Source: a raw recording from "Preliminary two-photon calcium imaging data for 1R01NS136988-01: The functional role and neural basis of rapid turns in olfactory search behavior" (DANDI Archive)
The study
In the fly's central complex, GLNO neurons relay self-motion information through the paired noduli to the compass (EPG) neurons, which track heading. Tethered flying Drosophila are imaged during mechanical or visual stimulation simulating rotation at different speeds, to ask how mechanosensation contributes to estimating self-rotation during rapid flight turns (saccades).

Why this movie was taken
It is one of many recordings, here a session with visual yaw motion in a 3-day-old female (sub-19; UAS-GCaMP7f; UAS-tdTomato x R76E11-Gal4). The two noduli lie one above the other; which is the fly's left is not stated. Left panel: GCaMP7f, brighter with calcium. Right panel: tdTomato, an activity-independent reference, same field. The file's channel labels appear swapped, so channels were identified from their dynamics. The clip covers 0 to 59.67 s (157 frames, about 0.38 s apart, each averaging 6 raw frames), an excerpt of a longer recording. Background was subtracted, the image smoothed, and contrast fixed separately for each panel; motion and bleaching were not corrected for this clip. Scale, stimulus times and wing movements are not given; the picture may be rotated or mirrored. The excerpt was not chosen for its content and may be uneventful.

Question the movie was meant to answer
Does calcium in the GLNO neurons of the two noduli change during a flight session with visual yaw motion, and if so, when and on which side?

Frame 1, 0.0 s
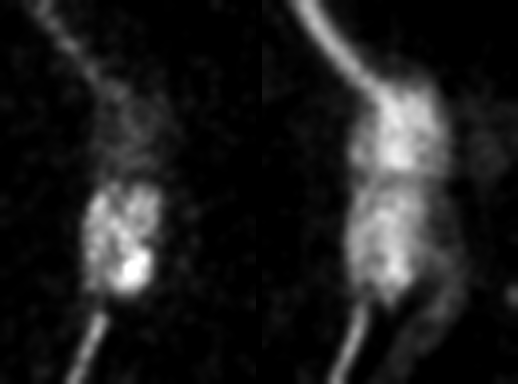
GLNO neurons are the self-motion input to the fly's compass. Each sends a neurite from the lateral accessory lobe region into a nodulus, where, as known from connectomics, its terminals contact PEN neurons; these push the EPG heading bump around the ellipsoid body when the fly turns. Because rotation has a sign, the two sides can carry opposing signals, so the left-right difference is informative. The experiment asks whether visual yaw motion during tethered flight changes calcium in these terminals, and on which side.

The tdTomato reference shows both noduli filled with labelled arbor, each joined by its own neurite bundle; a fainter labelled tract runs beside the lower nodulus with little GCaMP counterpart. Calcium, however, is already strongly lopsided: GCaMP7f is bright in the lower nodulus and its incoming neurite, but faint in the upper one, although tdTomato is at least as strong there. More arbor in the lower nodulus therefore cannot explain the imbalance. Within it, one lobe at the neurite end is brightest, perhaps a more active group of terminals or compartment.

Probably the lower-side GLNO neurons are more active, by ongoing turning drive or tonic bias, though unequal GCaMP expression could contribute. One frame cannot separate these, and stimulus timing is unknown.

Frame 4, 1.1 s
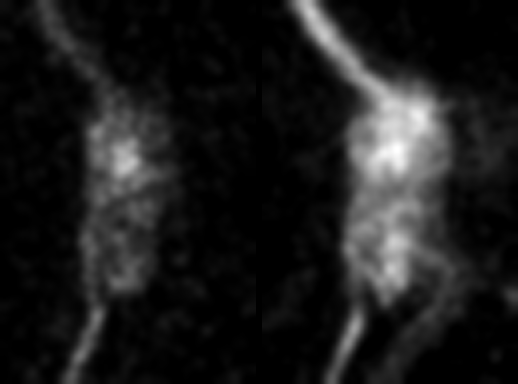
The balance between the two noduli has reversed within about a second: the lower-side GLNO terminals lose calcium and the upper-side terminals begin to gain it. In the lower nodulus, GCaMP7f falls steadily to about two fifths of its starting level, the brightest lobe having gone by 0.4 s and the rest following. The upper nodulus stays dim until 0.8 s, then brightens by 1.1 s, most strongly in a central patch. Both noduli remain well labelled with tdTomato, so loss of focus cannot explain the lower decline; the slight tdTomato rise under the upper patch copies GCaMP7f in place and size, so it is probably green light leaking into the reference rather than a shift of plane.

This argues against tonic bias or unequal expression as the main cause of the starting imbalance, since neither alone produces a reversal. More likely, drive to the lower-side neurons dropped, with indicator decay smoothing the fall, and drive to the other side rose later. That fits a change in turning direction, whether from visual motion or the fly's own steering, but with one switch and no stimulus times this is a guess.

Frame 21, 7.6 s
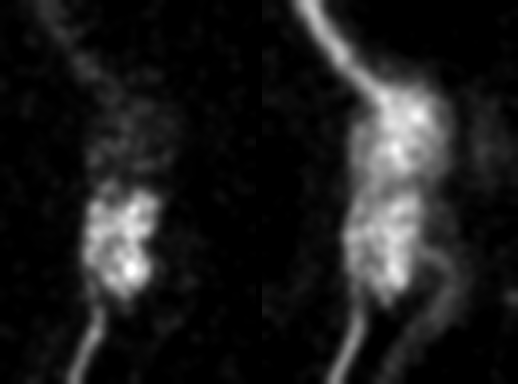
The GLNO neurons of the two sides now alternate, one nodulus's calcium high while the other's is low. The upper-side lead that began at 1.1 s lasts until 5.7 s, with one lapse at 2.3 s when both noduli are dim. GCaMP7f is strong again in the upper nodulus from 2.7 s, stays high to 4.6 s and falls by 5.0 s to a weaker lead. The lower side takes over by 6.1 s, falters at 6.9 s, and then climbs to clear dominance by 7.6 s, returning to the starting pattern. The incoming neurites broadly follow their own noduli, more slowly, so whole neurons are probably changing activity, not just local terminals.

While the upper side is active, the lower nodulus and its neurite sink below their 2.3 s level, which hints at push-pull drive: excitation on one side with reduced tonic activity on the other, although slow decay from the earlier activity could contribute. tdTomato changes only modestly and in step with GCaMP7f, as leakage into the reference would produce. A signed rotation signal, visual or from the fly's own steering, would fit, but this is unproven without stimulus times.

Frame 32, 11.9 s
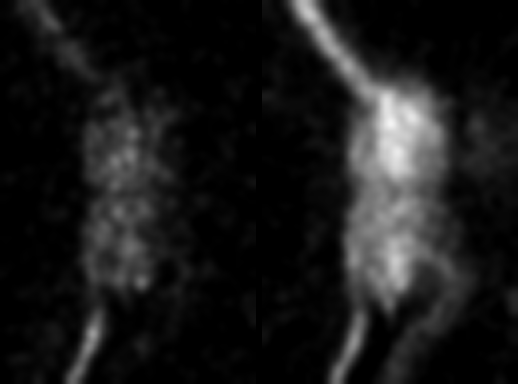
The lower-side GLNO terminals hold high calcium for at least 3.5 s, then lose most of it within 0.8 s, ending the lopsided state. GCaMP7f in the lower nodulus stays bright from 7.6 to 11.1 s, with only shifting bright patches inside it, while the upper nodulus remains dim; by 11.9 s the two are nearly equal. Because the signal can vanish this fast once activity stops, the plateau implies continued drive, and the quick fall suggests that drive was cut sharply. A single saccade, a rapid turn, would not sustain this; prolonged visual rotation or held steering would.

The upper nodulus and its neurite brighten only slightly as the lower side falls. Lower tdTomato dims modestly, by about as much as leakage of the lost GCaMP7f signal would predict, and far too little to explain the loss.

The lower neurite stays fairly bright after its terminals dim, which weakens my claim that whole neurons change together: calcium may clear more slowly there, or the terminals may be regulated locally.

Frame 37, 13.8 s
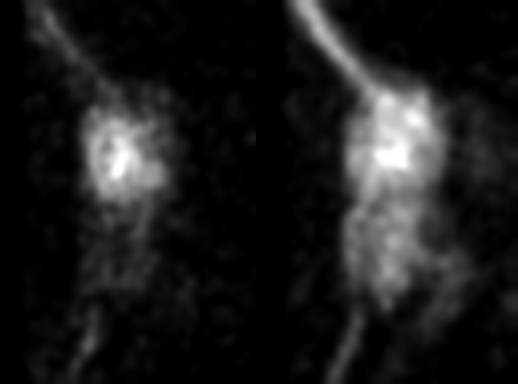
The GLNO neurons switch sides again, and the lower side falls before the upper side rises. The lower nodulus first recovers briefly, with GCaMP7f peaking at 12.6 s while the upper nodulus dims. So I was wrong to treat 11.9 s as a clean end to lower-side activity. By 13.0 s both are fairly low; upper-side calcium then begins rising at 13.4 s and is strong at 13.8 s, when the lower nodulus is faint.

This second return to the upper side strengthens the push-pull reading: probably one side is excited while the other loses tonic drive, with the dim gap marking passage through balance. A reversal of visual motion or of the fly's own steering would fit equally well.

tdTomato brightens in the upper nodulus's core, where GCaMP7f rises most, and changes little in the lower nodulus after 13.4 s. That pattern fits leakage into the reference better than a shift of plane, and the rise in upper GCaMP7f far exceeds it. The upper neurite brightens much less than its terminals, through slower calcium dynamics or local terminal regulation.

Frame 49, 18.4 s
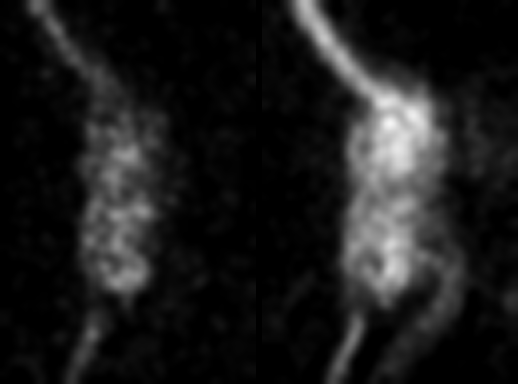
The upper-side GLNO neurons keep the lead for about four seconds, but in surges rather than at a steady level, and the lower side then overtakes them. Upper-nodulus GCaMP7f drops at 14.5 to 14.9 s, is high again from 15.3 to 16.4 s, and sinks at 16.8 s to equality with the lower side at 17.2 s. It surges back almost fully at 17.6 s and collapses by 18.4 s. Upper tdTomato rises and falls slightly with each surge, by about a tenth, as leakage of GCaMP7f into the reference would produce; the surges themselves are several times larger and reflect calcium. Each peaks in much the same patch, facing the lower nodulus, probably where the most strongly driven terminals lie.

Lower-side calcium stays low during the surges, edges up in the 17.2 s gap and passes the upper side by 18.4 s, fitting push-pull drive. Repeated steering bouts, saccades or uneven visual motion could cause the surges; nothing here separates them.

The lower neurite, still visible at 13.8 s, fades by 16.1 s and returns with its terminals, favouring slower calcium clearance there over the purely local terminal regulation I considered.

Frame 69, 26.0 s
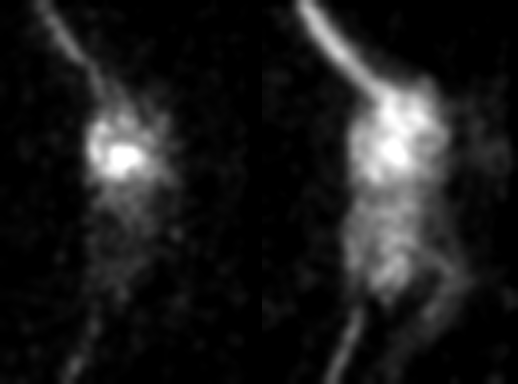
The GLNO neurons change sides more often now, with two lower-side bouts and a strong upper-side surge between them. Lower-nodulus GCaMP7f jumps to clear dominance at 18.7 s, peaks at 19.1 s and subsides by 19.9 s. The upper nodulus surges at 20.3 to 20.7 s, weakening by 21.0 s. The lower side returns at 21.4 s, is brightest at 21.8 to 22.2 s and ebbs to balance by 24.1 s. The upper nodulus leads from 24.5 s and surges at 26.0 s, again in the patch facing the lower nodulus. The bouts last about one to two and a half seconds, shorter than the earlier 3.5 s plateau, so lead times vary; irregular steering fits, as would a varying visual stimulus.

Neither side is strongly active while the other is, further supporting push-pull drive. The lower neurite outlasts its terminals at 24.9 s and fades by 26.0 s, consistent with slower clearance from whole-neuron activity.

At 26.0 s tdTomato also brightens in the upper core, just where GCaMP7f does. Leakage into the reference explains this better than a change of plane, and it is too small to explain the switch.

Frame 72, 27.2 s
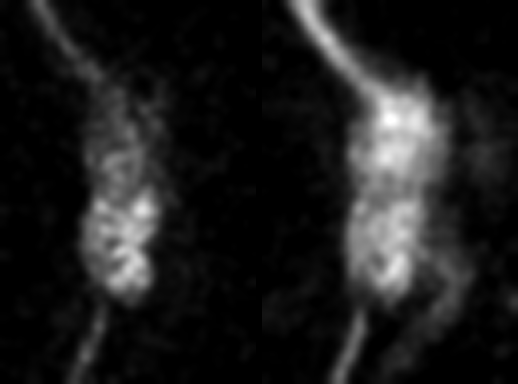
The GLNO neurons swap sides almost at once, with no sampled dim interval between the two states. Upper-nodulus GCaMP7f eases by about a sixth at 26.4 s, and its favoured patch partly recovers at 26.8 s while the lower terminals remain faint. By 27.2 s the upper nodulus has lost about half its signal and the lower one is bright throughout, with its neurite brightening too, so whole lower-side neurons were probably recruited. My earlier idea that a dim gap marks passage through balance is therefore not a general rule: any gap here was shorter than about 0.4 s. Loss of drive on one side nearly coincident with excitation of the other fits push-pull input and an abrupt reversal of turn direction, visual or self-generated.

Lower tdTomato brightens modestly as upper tdTomato dims, each in the direction of its own GCaMP7f and by the small amount that leakage into the reference would give. A plane shift is not needed to explain the swap, and neither effect could create it.

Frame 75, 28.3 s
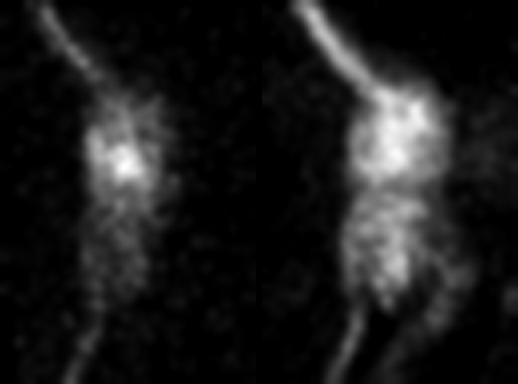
The lower-side GLNO neurons fire only a brief bout before the upper side takes over again. Lower-nodulus GCaMP7f peaks at 27.5 s, while the upper nodulus dims further, then loses about half of its rise by 27.9 s. Upper-side calcium is still low then, and surges by 28.3 s in its usual patch facing the lower nodulus as the lower terminals fall further. Lower tdTomato dims by only about a tenth at 27.9 s, as expected if some GCaMP7f light leaks into it, so the fall is a real loss of calcium. The slight brightening of upper tdTomato is likewise far too small to explain the surge.

The 27.2 s swap therefore looks less like a lasting reversal than a bout of about a second interrupting upper-side activity. Its rapid fall implies drive stopped near the peak, so a saccade or short steering correction could explain it, as could a brief visual reversal. Lower drive was withdrawn before upper calcium visibly rose; release from mutual inhibition would fit that order, but so would separate inputs.

The lower neurite is still brightening at 27.9 s and fades by 28.3 s, again lagging its terminals.

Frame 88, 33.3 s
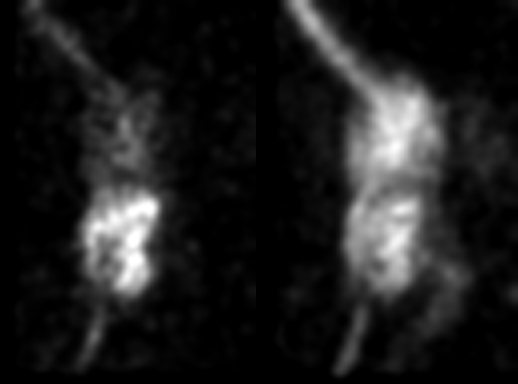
The upper-side GLNO neurons fire two groups of bouts separated by a pause, and then the lower side takes over within a second. Upper-nodulus GCaMP7f stays high to 29.5 s and ebbs to a dim, nearly balanced state at 30.6 s, and the lower side edges slightly ahead at 31.0 s. The upper side leads again from 31.4 s, dips at 32.1 s and peaks at 32.5 s, in the patch facing the lower nodulus. Passing through balance therefore need not lead to a lasting switch: drive to the upper side apparently lapsed and returned, as paused steering or an uneven visual stimulus could cause.

At 32.9 s the two sides are equal at an intermediate level, and by 33.3 s the lower terminals are intensely bright and the upper ones dim. This again fits push-pull drive and probably a reversed turn signal. The lower neurite has hardly brightened yet, consistent with its slower calcium dynamics.

Lower tdTomato brightens modestly in the same pattern as GCaMP7f, which points to leakage into the reference; the tissue barely shifts, and the opposite GCaMP7f changes are far larger.

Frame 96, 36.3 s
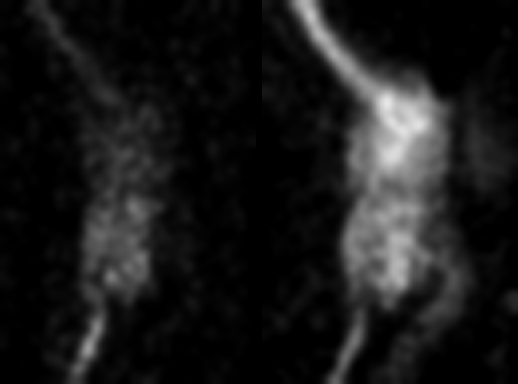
The lower-side GLNO neurons hold a strong bout for about two and a half seconds, then lose drive quickly. Lower-nodulus GCaMP7f stays high from 33.3 to 35.6 s, weakens by 36.0 s and is down by more than half at 36.3 s, though still about twice the upper level. Such a plateau needs continued input, so sustained visual rotation or held steering fits better than one saccade. Much the same terminals stay brightest around a darker pocket near the neurite entry, probably reflecting the arbor's layout.

The upper terminals stay suppressed throughout and have not visibly risen as the lower side falls. If mutual inhibition links the sides, its release alone does not raise upper calcium at once; a return to balance between separate inputs would also fit.

The lower neurite brightens by 33.7 s, after its terminals, and outlasts them at 36.3 s. This lag in both directions supports slower calcium dynamics there. Lower tdTomato dims slightly with the GCaMP7f, far too little to explain the collapse.

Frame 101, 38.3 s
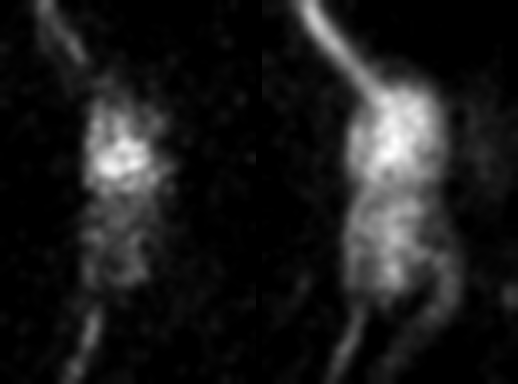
The lower-side GLNO neurons pause near balance, fire one brief, intense burst, and then yield quickly to the upper side. Both noduli are dim at 36.7 s, and lower GCaMP7f edges up at 37.1 s before the whole lower nodulus flares at 37.5 s. So the fall ending at 36.7 s was a pause in lower-side activity, not a handover.

By 37.9 s lower calcium has dropped to an intermediate level as upper calcium rises to match it. By 38.3 s the upper terminals surge in their usual patch and the lower ones dim further. The fast fall means drive stopped near the peak, so a saccade or short correction is plausible, followed by a turn signal of opposite sign; a brief visual reversal would also fit.

Upper calcium did not surge during the earlier pause, so loss of lower activity alone is probably not enough; the upper side likely needs its own excitation, or rebound after strong inhibition. tdTomato brightens modestly in the lower nodulus at 37.5 s, in step with GCaMP7f and probably through leakage, too little to explain the flare.

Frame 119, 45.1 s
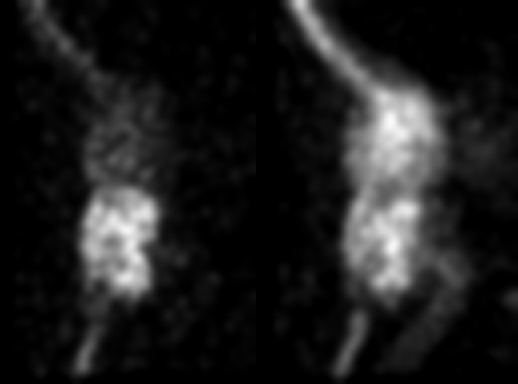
The upper-side GLNO neurons lead most of this interval, but in at least four short bouts rather than one sustained lead. Upper-nodulus GCaMP7f is high from 38.3 to 39.8 s, and the lower terminals then take a brief lead at 40.2 s. The upper side is strong again from 40.5 to 41.7 s and fades until both noduli are dim at 42.5 s. It returns at 42.8 to 43.2 s, meets the lower side at an equal, intermediate level at 43.6 s, and recovers at 44.0 s. Each interruption lasts only one or two samples, so drive lapsed or briefly reversed and came back within about a second. Repeated short steering corrections or saccades, or a fast-changing visual stimulus, fit this better than prolonged rotation.

The lower side edges ahead at 44.8 s, and by 45.1 s calcium fills its nodulus while the upper terminals are dim, again fitting push-pull drive and a probable turn reversal. The dim gap at 42.5 s differs: both inputs seem to have lapsed together. The lower neurite, which had faded by 40.9 s, brightens with its terminals at 45.1 s, suggesting whole-neuron recruitment.

Lower tdTomato brightens at 45.1 s in the pattern of the calcium signal, so leakage into the reference is likely, but it cannot account for such a large, opposite change.

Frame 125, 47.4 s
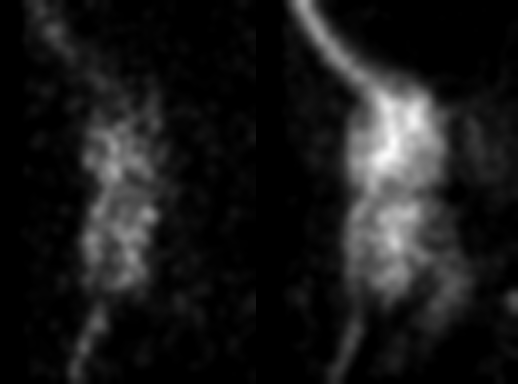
The lower-side GLNO neurons hold strong drive for about two seconds, with one brief lapse, then lose it as the upper side begins to gain calcium. Lower-nodulus GCaMP7f stays high to 45.9 s, dips by about a third at 46.3 s, recovers by 46.7 s and is still high at 47.0 s, so input was renewed rather than simply decaying. Uneven visual rotation or successive steering bouts would fit. The upper terminals stay faint through the dip, again suggesting that a lapse on one side does not by itself excite the other, though the lapse was short and incomplete.

Between 47.0 and 47.4 s lower calcium drops sharply while the upper patch facing it rises to near balance. This resembles the crossover at 37.9 s, but whether it is a handover or a pause is not yet clear.

The lower neurite is brightest at 45.9 to 46.3 s, after its terminals peak, fitting its slower dynamics. Lower tdTomato dims at 46.3 s only as far as leakage of the lost GCaMP7f would predict. At 47.4 s it dims about a tenth further, so a small movement may deepen that fall but hardly explains it.

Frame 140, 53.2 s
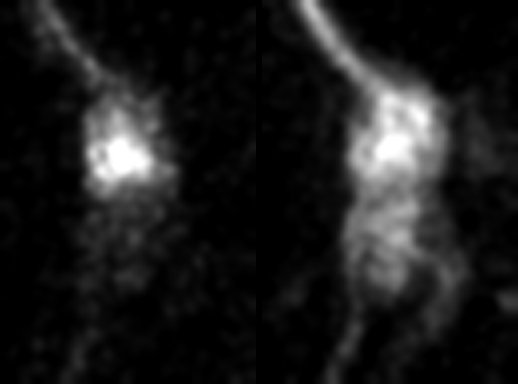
The lower-side GLNO neurons fire once more, both sides then go quiet, and the lead alternates quickly until the upper side surges. Lower-nodulus GCaMP7f is bright again at 47.8 to 48.2 s while upper calcium falls, so the near balance at 47.4 s was a pause, not a handover. By 49.3 s both noduli are much dimmer than at 47.4 s, and they stay low for more than a second. Their summed activity is therefore not fixed, and strict push-pull cannot be the whole story; both inputs probably lapsed, perhaps during straight flight or little visual motion.

Upper calcium then steps up abruptly at 50.9 s, mostly in its favoured patch, and holds a moderate lead to 51.6 s. It yields to a modest lower-side bout at 52.0 s, the two are level at 52.4 s, and the upper side surges from 52.8 s to a peak at 53.2 s as the lower terminals go faint. Such short bouts fit steering corrections or a changing visual stimulus.

The upper neurite brightens too, supporting whole-neuron recruitment, while the lower one outlasts its terminals at 49.0 to 49.3 s. Upper tdTomato also brightens in the active patch, as leakage into the reference would produce; this hardly accounts for the surge.

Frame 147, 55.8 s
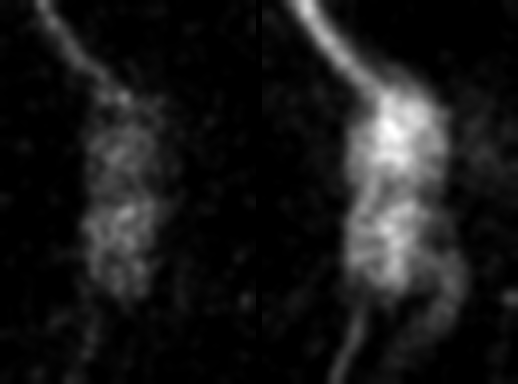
The upper-side GLNO neurons sustain their bout for about two seconds, then lose drive abruptly, and the lower side takes only a weak lead. Upper-nodulus GCaMP7f drops from its peak by 53.6 s, partly recovers by 54.3 s, eases by 55.1 s and collapses by 55.5 s. The partial recovery is small but suggests renewed input, as uneven visual motion or successive steering corrections could supply.

At 55.5 s both noduli are fairly dim, the lower one close to its faintest; lower calcium rises only by 55.8 s. Withdrawal on one side thus again precedes gain on the other, fitting release from inhibition or separate inputs passing through balance. Lower tdTomato brightens slightly too, no more than leakage of the GCaMP7f rise would predict, so this modest rise is probably real, though a handover is not yet certain.

The upper neurite stays bright at 55.8 s after its terminals fade, so slow calcium clearance is probably common to both sides' neurites. Upper tdTomato dims by less than a tenth through the collapse, which confirms a real calcium loss; that small dimming is itself about what leakage predicts.

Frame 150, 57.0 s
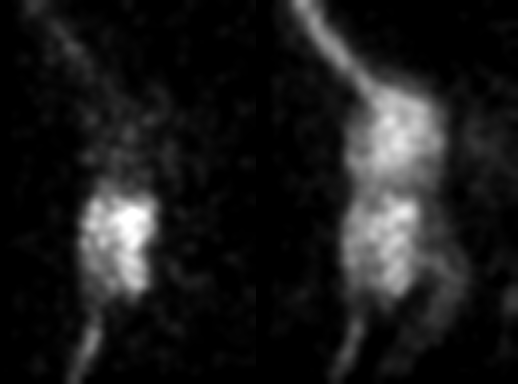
The lower-side GLNO neurons now complete the takeover that was uncertain at 55.8 s, and they do so by ramping up. Lower-nodulus GCaMP7f is clearly up by 56.2 s and near its ceiling by 56.6 to 57.0 s, while upper calcium, already low, sinks close to background. This climb over about a second is slower than the flare at 37.5 s and needs continuing input, so building visual rotation or gradually increasing steering fits better than one saccade.

The further upper-side loss as the lower side rises again fits push-pull drive. By 57.0 s calcium concentrates in a patch facing the upper nodulus, where the arbor may be denser or more strongly driven. Lower tdTomato rises by only about a sixth, in step with GCaMP7f and no more than leakage would give, so movement cannot explain the rise.

The lower neurite brightens from 56.2 s and is still climbing at 57.0 s, when its terminals have levelled off. This supports whole-neuron recruitment with slower calcium dynamics in the neurite on rising as well as falling calcium. The upper neurite fades by 57.0 s, after its terminals, so slow clearance there still holds.

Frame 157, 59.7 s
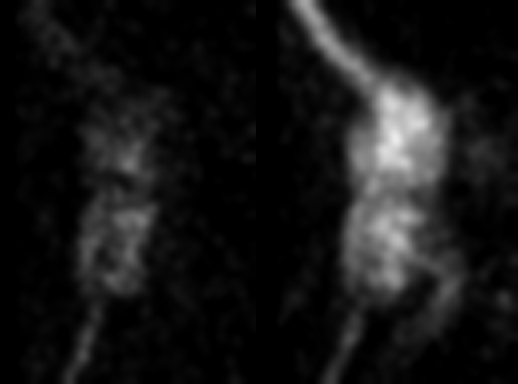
The lower-side GLNO neurons hold strong drive for about another second, then lose it, and both sides go quiet. Lower-nodulus GCaMP7f stays intense through 57.8 s, weakens slightly by 58.1 s, halves by 58.5 s and is low by 58.9 s, with only a faint rebound at 59.3 s. Drive therefore probably ended around 58 s, as expected if rotation or held steering stopped.

The upper terminals gain almost nothing as the lower side falls. As at 49.3 s, both inputs seem to have lapsed together, perhaps in straighter flight or weak visual motion, so losing one side's activity again does not by itself excite the other. In the last frame the usual upper patch brightens faintly, which is too little and too late to establish a new upper-side bout.

The lower neurite outlasts its terminals at 58.9 s, again fitting slow clearance. Lower tdTomato dims only modestly, much as leakage of the lost GCaMP7f would predict, too little to explain the collapse.

Over this minute, calcium clearly changed in both noduli, mostly in alternation; without stimulus or wing records, visual motion and self-generated turning cannot be separated.

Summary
GLNO neurons carry self-motion signals into the noduli; in other work, their PEN targets help shift the EPG heading bump when the fly turns [PMC5440168, PMC9477501]. Here, calcium in the two sides' terminals mostly alternated (correlation about -0.7), with some twenty changes of lead in a minute. The lower nodulus led at 0–0.8 s, from 6.1 to 13.0 s with two dips, at 18.4–19.9, 21.4–23.7, 27.2–27.9 and 33.3–36.3 s, in a burst at 37.5 s, at 44.8–49.0 s with a dip at 47.4 s, and strongly at 56.2–58.1 s. The upper led at 1.1–5.7 s with a lapse at 2.3 s, in surges from 13.4 to 18.0 s, and at 20.3–21.0, 24.5–26.8, 28.3–30.6, 31.4–32.5, 50.5–51.6 and 52.8–55.5 s. From 38.3 to 44.4 s its lead came in four short bouts, broken by a lower-side bout at 40.2 s, a dim gap at 42.5 s and balance at 43.6 s. Leads lasted from a single sample to about 4 s without a break (lower, 7.3–11.5 s). Some handovers passed through a dim interval, while that at 27.2 s was nearly immediate. Both sides were quiet at 2.3, 36.7, 42.5, 49.3–50.1 and about 58.9 s. Opposing drive, such as a signed rotation signal, probably explains the alternation, but the mutual lapses rule out a strict seesaw.

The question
The movie answers it partly. Calcium clearly changes in both noduli, about four- to sixfold in displayed brightness, repeatedly and mostly in opposite directions: the lower side is high at 0 and 33.3 s, the upper at 13.8 s, both are intermediate at 47.4 s, and both are low near the end. tdTomato changes far less, and its small changes copy GCaMP7f in time and place, so they probably reflect leakage into the reference; movement is slight and cannot create the switches. The movie cannot show whether visual yaw caused these changes, because stimulus times and wing movements are missing; self-generated steering would fit equally well. The noduli also alternate in a fly given mechanosensory instead of visual stimulation, so alternation alone is not evidence of a visual response. In another visual-yaw fly both noduli were sometimes high together, so exclusive activity is not universal. Nor can the noduli be assigned to the fly's left and right, so turn direction remains unknown.

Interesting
1. Losing activity on one side does not reliably excite the other (36.3–36.7, 49.3 and 58.5–59.3 s). Each side probably needs its own excitation, even if mutual inhibition contributes. I am moderately confident; silencing one side while imaging the other would test this.

2. Neurite calcium lags terminal calcium by roughly half a second to a second on both sides, outlasting it on the fall (lower: 24.9, 36.3, 58.9 s; upper: 55.8 s) and often trailing on the rise (lower: 33.7, 57.0 s). Slower calcium dynamics in the neurite are likely, though local terminal regulation remains possible, and fading of the lower neurite's tdTomato makes late amplitudes there less reliable. Faster imaging during brief, controlled activation would separate these.

3. Upper-side surges repeatedly peak in almost the same patch, facing the lower nodulus (16.1, 26.0, 32.5, 53.2 s). Movement is an unlikely cause, since the patch stays put, but strongly driven terminals, a nodulus compartment or denser arbor could each explain it. I am confident the patch recurs and unsure what it is; imaging through several planes, with single-cell labelling and a leakage-free reference, would test it.

